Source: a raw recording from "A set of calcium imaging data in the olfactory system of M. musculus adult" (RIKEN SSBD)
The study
In vivo two-photon GCaMP imaging of the adult mouse olfactory system (sensory neuron cell bodies, their axon terminals in olfactory bulb glomeruli, and mitral/tufted cells), comparing activity during nasal airflow and during odors at several dilutions.

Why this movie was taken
It is one recording of that collection, not chosen for what it shows. A living, tracheotomized mouse is given hexylaldehyde (1:100, inferred from the file name) under artificial sniffing (one cycle per 0.6 s, inferred). GCaMP3 reports calcium in olfactory bulb mitral/tufted cells (dendrites in glomeruli, inferred). Both panels show the same 509 x 509 µm field. Left: fluorescence in gray. Right: dF/F against the mean of 48-53 s; black no change, red +30%, yellow +80%, white +150% or more, blue -25%, cyan -50%. There are 88 frames, 0.429 s apart, from 39.9 to 77.3 s of an 81 s recording, as a 3-frame running mean. Stimulus times are not recorded; onset at about 55 s is inferred from other trials of the series. There is no motion or bleaching correction, and detector offset is not subtracted. Sniffs cannot be resolved; fast flicker or banding may be aliasing.

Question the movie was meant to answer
Does fluorescence change around the inferred odor time, and if so where, in which direction and for how long?

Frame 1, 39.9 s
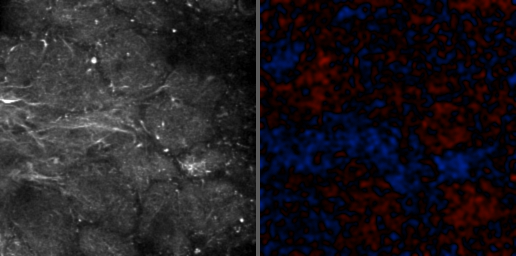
The system is the input layer of the mouse olfactory bulb, where mitral and tufted cells collect odor information. Each rounded patch of fine neuropil is probably a glomerulus, in which the cells' apical dendrites branch into tufts; the brighter strands crossing between patches are probably dendrites or other processes of labelled cells. From other work, sensory neurons expressing the same odorant receptor converge on one or a few glomeruli and release glutamate onto these tufts, while local interneurons inhibit them and neighbouring glomeruli. Depolarization and spiking admit calcium, which GCaMP3 reports with a lag, so fluorescence follows activity only indirectly. Tracheotomy separates breathing from nasal airflow, letting artificial sniffs deliver hexylaldehyde at a set rhythm and show which glomeruli it excites or suppresses.

About 15 s before the inferred odor onset, the network is near its resting level, with no strongly active glomerulus. Several glomerulus-sized regions sit slightly above the later 48-53 s reference, while the strand-rich central zone and the area around a bright tuft sit slightly below it. These coherent patches could reflect spontaneous or airflow-driven activity differing between glomeruli, but the roughly horizontal banding also fits sniff aliasing or slight tissue movement, so one frame cannot decide.

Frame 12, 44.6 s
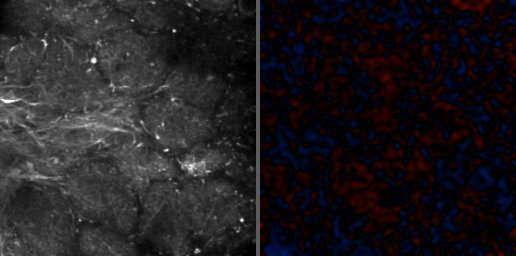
The mitral/tufted network stays at rest over these five seconds, with no glomerulus starting a sustained calcium response. The glomerulus-sized differences seen at 39.9 s have almost gone by 40.8 s, so they were brief and did not reflect stable differences in resting calcium between glomeruli. The strand-rich zone rises by about 5% near 40.3 and again near 42.0 s, dips in places near 42.9 s, and is slightly up with its neighbouring tufts near 43.3-43.8 s before fading. The glomerulus at the lower right, first above the reference, now sits near or slightly below it.

Such small reversals could come from airflow-driven or spontaneous input reaching the tufts, with local inhibition limiting it; GCaMP3 can rise and decay within about a second. Their recurrence in the same zone every one to two seconds also suits sniff aliasing, in which activity or slight movement tied to each sniff is sampled too slowly. The steady shapes of the tufts and dendrites argue against a large shift in focus. This fluctuation sets the level an odor response must clearly exceed.

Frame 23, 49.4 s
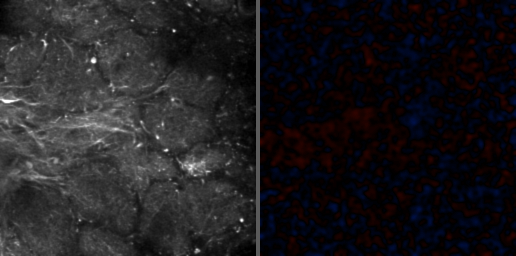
The mitral/tufted network is still at rest, and no glomerulus has started a lasting calcium response. A faint rise, about 7% at most, appears at 45.1 s across the strand-rich zone, the tufts beside it and the bright tuft, spreads over several central glomeruli, and is gone by 47.2-47.6 s, when the strands dip slightly. The strands are weakly positive again at 48.1 s and at 49.4 s, while part of the adjoining glomerulus is weakly negative.

The rise crosses glomerular borders, so it does not look like input through one receptor type, which should fill a single glomerulus. A shared influence is more likely: airflow reaching many sensory neurons, a network-wide shift in excitability, or slight tissue movement or sniff aliasing. The opposite signs at 48.1 and 49.4 s could suggest local inhibition, but they are too small and brief to support it. The calmer map from 48 s is partly built in, because these frames belong to the reference itself, so it does not show that activity has fallen.

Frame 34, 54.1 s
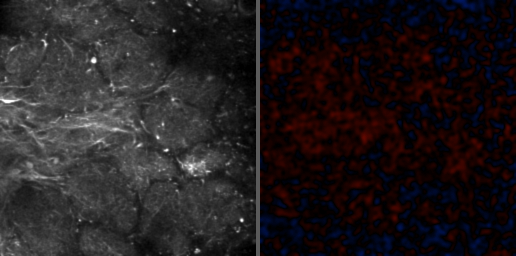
The mitral/tufted network stays near rest until about 53 s, then shows another broad, weak rise at 54.1 s. Calcium is up by about 5% across the strand-rich zone, the glomeruli beside it and the bright tuft, no more than in the rise at 45.1 s, while tissue at the top and bottom of the field is slightly down. Before this, the strand zone swings from weakly positive to negative and back within a second or so.

These swings have a regular rhythm: in the strand zone and bright tuft they return about every 1.5 s, which is the period expected when a 0.6 s sniff cycle is sampled at this frame rate. They therefore probably reflect something tied to each sniff, either airflow-driven mitral/tufted activity or slight tissue movement. The rise at 54.1 s fits this rhythm, so it is probably not the first odor-driven depolarization.

The small upper-left glomerulus brightens at 50.2 s and is slightly below reference by 52.4 s. Because that change largely follows its outline, it could be spontaneous or airflow-driven input to this one glomerulus, unlike the border-crossing swings.

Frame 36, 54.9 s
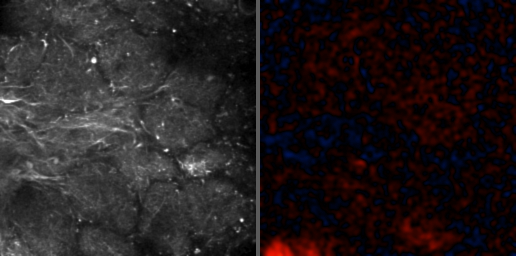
Odor-driven input has probably begun to reach the mitral/tufted tufts. Calcium rises to roughly +30% in a glomerular region at the bottom-left edge of the field, and more weakly in a second patch near the lower right. The first was near reference at 54.5 s, so it climbed within about one frame, in a compact area and well beyond the earlier flicker. That selectivity fits glutamate release from sensory neurons whose receptors bind hexylaldehyde, depolarizing the tufts in their target glomeruli. The timing matches the inferred onset. Frame averaging blurs the exact start, and if lines are scanned downward, the lower glomeruli would also be sampled later, so their lead may not be biological.

The rise of the strand-rich zone at 54.1 s does not persist: it falls from about +5% to slightly below reference by 54.9 s. That dip could be inhibition recruited by the odor, but it fits the earlier sniff-period swings.

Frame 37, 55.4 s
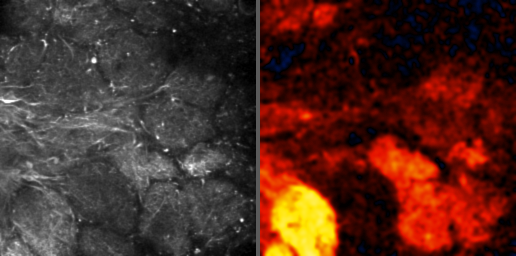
The odor response is now unmistakable: sensory input is strongly depolarizing the tufts of particular glomeruli. Within one frame, the large lower-left glomerulus reaches about +80% across its whole profile, and its small neighbour in the bottom-left corner about +50%. The glomerulus beside the bright tuft, just above the lower-right pair, reaches about +45%, the bright tuft and the lower-right pair about +25-35%, with weaker rises at the upper-left corner and right of centre.

Between the two strongest groups, one glomerulus stays near reference, with sharp borders. This selectivity fits separate receptor channels with different hexylaldehyde sensitivity, and neither movement nor a shared change in excitability explains it easily. Several channels probably respond because the dose is high.

At 54.9 s only the lower part of the large glomerulus was lit, so the apparent lead of the bottom glomeruli probably reflects line-by-line scanning during onset. The strand zone is now weakly positive, which weakens the inhibition reading of its dip; the small upper-left glomerulus is slightly negative, too briefly to call suppression.

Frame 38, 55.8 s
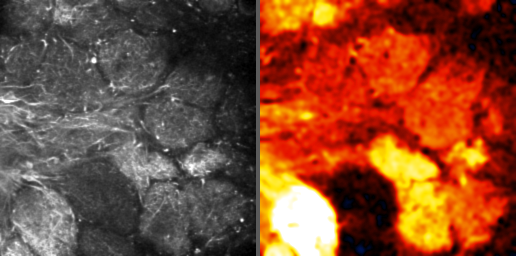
The odor response is strengthening and recruiting more glomeruli. The large lower-left glomerulus now reaches +150% or more, the glomerulus just above the lower-right pair about +100%, the bright tuft, the left of the lower-right pair and the upper-left corner roughly +60-90%, and round glomeruli above and right of centre rise to roughly +40%.

The upper-central glomerulus was near reference at 55.4 s, when the upper-left corner, scanned at a similar time, was already rising. Line scanning therefore cannot explain that difference, although frame averaging blurs true latency. Its sensory input is probably weaker or slower, as expected if its receptor binds hexylaldehyde less well.

The strand zone rises to about +20-35%, perhaps from spikes carrying calcium entry into the mitral/tufted processes, or from out-of-focus neuropil. The glomerulus between the strongest groups stays near reference, so neither a uniform brightness change nor widespread light spill explains the pattern. Its input may be absent or offset by inhibition. The small upper-left glomerulus is now weakly positive, so its earlier dip was not lasting suppression.

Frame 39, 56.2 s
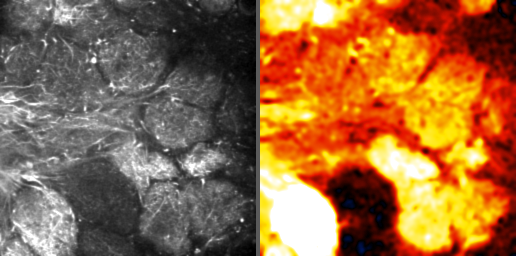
The later-recruited glomeruli are catching up as odor drive continues. The upper-central glomerulus and the pair of profiles right of centre rise from about +35-40% to +60-70%, each filling most of its profile. This favours slower or later input to the upper-central glomerulus over the simply weak input I proposed at 55.8 s. Repeated sniffs probably keep releasing glutamate onto these tufts, and calcium and GCaMP3 signal decay too slowly to reset between sniffs, so the signal sums; frame averaging also smooths the climb.

The glomerulus just above the lower-right pair and part of the upper-left corner now reach about +140-150%, the bright tuft about +95%, and the lower-right pair +70-100%. The large lower-left glomerulus is beyond the dF/F scale, but its fluorescence is still about a third higher than at 55.8 s, so its mitral/tufted tufts are still gaining calcium.

The glomerulus between the strongest groups still stays near reference as its neighbours intensify, so its mitral/tufted cells seem to receive little net excitation. Because it is dim and detector offset remains, a small response could be understated.

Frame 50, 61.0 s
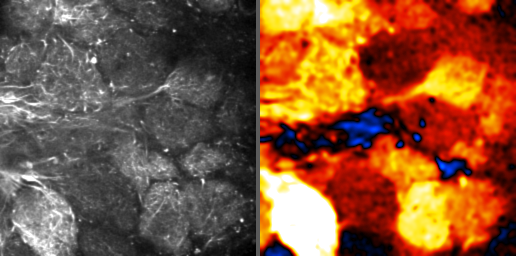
The mitral/tufted response peaks near 57 s, then splits into transient and sustained outputs. The upper-central glomerulus drops from about +75% at 56.7 s to below +20% within two seconds. The area right of centre proves to be two channels: the lower glomerulus falls to about +25%, while its upper neighbour and the process entering it, probably a dendrite bundle, hold at about +75% or more. The central-left glomerulus climbs to a similar plateau, and the large lower-left one stays beyond the scale, its fluorescence almost level from 56.2 to 60 s.

Selective decay argues against simple odor offset; receptor adaptation or growing inhibition through periglomerular and granule cells could explain it. The small bottom-left-corner glomerulus falls from about +100% to near or slightly below reference, and the central strand zone and the left edge of the bright tuft sink to about -20%. Loss of tonic, possibly airflow-driven, firing fits: the field does not shift sideways and most isolated bright points keep their contrast, which makes a focus shift unlikely although many strands fade from view.

The formerly unresponsive glomerulus climbs to about +17% while its brightest neighbours hold level or fall, so scattered neuropil signal explains it poorly and a weak, delayed excitation is more likely.

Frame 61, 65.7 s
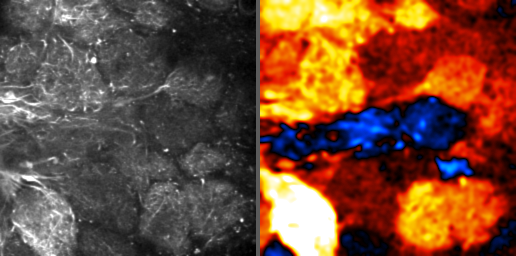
Excitation gives way to suppression in one channel while another is still being recruited, so the odor map keeps reshaping. The lower glomerulus right of centre slides steadily from about +25% to below reference, and by 65.7 s a shallow deficit of about 5-10%, deeper in places, fills most of its profile. It stops at a glomerular border, beside still-active tissue, which fits focus shift or bleaching poorly and suggests firing below tonic, possibly airflow-driven, levels. The strand zone and the left edge of the bright tuft also deepen, to about -25% and -35%. Periglomerular or granule cells could outweigh fading sensory input, but the input itself may drop: in other work, suppressive mitral/tufted calcium responses were nearly always accompanied by reduced glutamate signals in the same glomerulus (PMC8059884). Intrinsic after-hyperpolarization could also contribute.

The glomerulus just above the lower-right pair loses nearly all of its roughly +65%. The upper neighbour with the dendrite bundle drops to about +50%, mostly after 64 s, so its plateau was prolonged rather than fully sustained.

Meanwhile a small glomerulus at the top edge climbs from about +35% to +75%, as the central-left one holds. Odor offset alone cannot explain such opposite courses; slow input or release from inhibition could drive the late rise.

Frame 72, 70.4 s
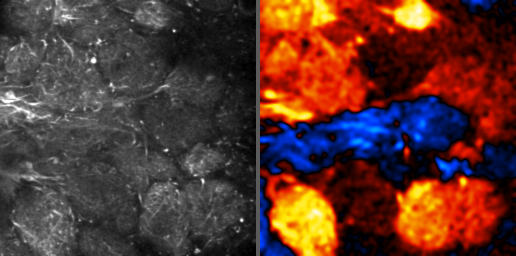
The whole mitral/tufted network changes state at about 67.2-68.7 s, some 12 s after onset, which probably marks the odor switching off. The large lower-left glomerulus comes back within the scale, from above +150% to about +90%, the upper neighbour with the dendrite bundle falls from about +40% to +20%, and the upper-left corner and then the central-left glomerulus decline. At the same moment other channels rise: the lower-right pair gains 15-20 points, the dim glomerulus beside it goes from about +12% to +20%, the bright tuft and small upper-left glomerulus brighten, and the deficit at the tuft's left edge halves to about -19%. A repeat trial of the same field shows the same turn at the same time, so it is locked to the stimulus and is not drift. Rises at offset fit release from odor-driven inhibition, and they fade by 70.4 s.

Tissue around the lower-left glomerulus drops below reference as that glomerulus falls, which may be suppression following excitation. The top-edge glomerulus continues to about +100%, so slow input or persistent firing could maintain it.

Suppression outlasts the excitation: the lower glomerulus right of centre bottoms at about -13% near 68-69 s, and the strand zone stays near -26%, with no rebound yet.

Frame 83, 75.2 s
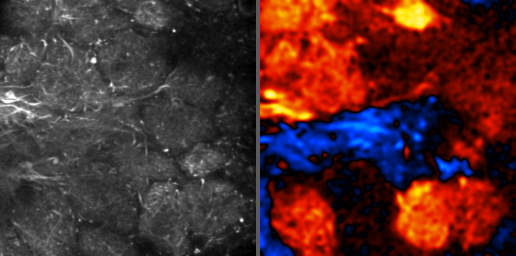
The mitral/tufted network is moving back toward rest, and one suppressed channel is now recovering. The lower glomerulus right of centre rises from about -10% to reference between about 71 and 73 s, its outer side first, leaving only its inner edge low. It does not overshoot, so inhibition or after-hyperpolarization is probably wearing off, or tonic input returning, without rebound firing. The strand zone stays at about -29%, so its suppression must last longer or have a different source.

The large lower-left glomerulus slides steadily from about +85% to +32%. That takes longer than GCaMP3 decay alone usually does, suggesting gradually waning input or firing after the probable odor offset. The glomerulus between the strongest groups is already back at reference by about 73 s, while its bright neighbours are still well raised, so its earlier weak rise was not simply scattered signal.

The top-edge glomerulus passes its late peak, slightly above +100% near 71 s, and eases to about +80%. The left of the lower-right pair declines slowly to about +40%, so active output or slow calcium clearance outlasts the others there.

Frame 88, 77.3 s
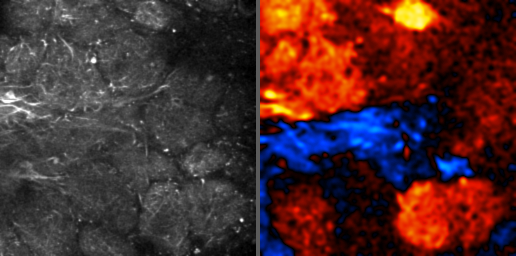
The mitral/tufted network keeps drifting toward rest but has not returned to it 22 s after the response began. The large lower-left glomerulus eases from about +32% to +18%, and the dendrite bundle right of centre fades toward reference, consistent with waning excitation and calcium clearance. The left of the lower-right pair slips from about +40% to +32%, while the top-edge glomerulus holds near +85%.

The strand zone stays near -29%, its fine pattern almost unchanged while neighbouring signals decay. Lasting suppression of tonically active mitral/tufted dendrites is the better reading, because the sniff-period swings that marked this zone before the odor have almost vanished since 70 s, although they continue in the lower glomerulus right of centre, so sniffing itself has not stopped. A simple focus shift fits poorly: most isolated bright points keep their contrast, and a repeat trial in the same field begins with the strands at their original brightness and loses them again with the same time course. A brief tissue or blood-volume change locked to each stimulus cannot be fully excluded.

Overall, the movie shows glomerulus-selective excitation from about 55 s, a sharp network-wide turn at 67-68 s, one delayed suppression that recovers, and a second that has not ended by 77.3 s.

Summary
Sensory neurons sharing a receptor converge on glomeruli, where they excite mitral/tufted tufts and local interneurons shape the output (known from other work). GCaMP3 follows the resulting calcium with a lag. From 39.9 to 54.5 s the network stays near rest, with weak swings, mainly in the strand zone and bright tuft, at the 1.5 s period expected from aliased sniffs. From 54.9 s, particular glomeruli are excited. By 55.8 s the large lower-left one exceeds +150% and several others reach +40 to +100%, while its neighbour stays near reference.

After about 57 s the channels diverge. The upper-central glomerulus falls within two seconds, the lower-left one stays beyond the scale until about 67 s, and a top-edge glomerulus climbs to about +100% by 69-71 s. The lower glomerulus right of centre passes from excitation to about -13%, then recovers by about 73 s, while the strand zone sinks to about -29% and stays there. At 67-68.5 s many glomeruli change together, some falling and others briefly rising, probably because the odor ends. Receptor adaptation, changing glutamate input and interneuron inhibition probably shape these courses. At 77.3 s several glomeruli are still raised.

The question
Yes. Fluorescence rises in selected glomeruli from 54.9 s, unmistakably at 55.4-56.2 s, close to the inferred odor time. Increases last from about two seconds to more than 20 s. Decreases occur in the lower glomerulus right of centre, below reference from about 65 to 73 s, and in the strand zone and the left edge of the bright tuft, from about 59 s to the end.

A repeat hexylaldehyde trial of the same field (Hexylaldehyde_9) gives nearly the same course in almost every region. It starts from the same baseline image, so the deficits reverse between trials or are recreated by each stimulus, and lasting drift does not explain them. A stimulus-locked movement or blood-volume change remains possible. Stimulus times are unrecorded and no airflow-only trial was available, so the odor as cause and 67 s as its end are inferences.

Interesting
1. The zones that swing with the aliased sniffs before the odor, the strand zone and the tuft's left edge, are the ones later suppressed, and their swings nearly vanish while other glomeruli keep theirs. The odor may silence airflow-driven mitral/tufted firing, through inhibition or reduced sensory input; in other work, suppressive mitral/tufted calcium responses nearly always accompanied reduced glutamate signals (PMC8059884). I am fairly confident that the drop is stimulus-locked, less so of its cause. Image glutamate and calcium together with a structural marker, with and without GABA block.

2. At 67-68.5 s the lower-right pair, the dim glomerulus and the bright tuft rise while the lower-left and right-of-centre channels fall. Release from odor-driven inhibition at offset could explain the rises. I am confident of the event, which the repeat trial shares, but not that it is offset. Record the valve signal and vary odor duration.

3. The top-edge glomerulus peaks near 70 s, about 15 s after onset, as the strongest channels decline, and a repeat trial shows the same. Slow sensory input, release from inhibition or persistent firing could explain this. I am confident of the rise, not of its cause. Image sensory terminals and mitral/tufted tufts together across odor dilutions.

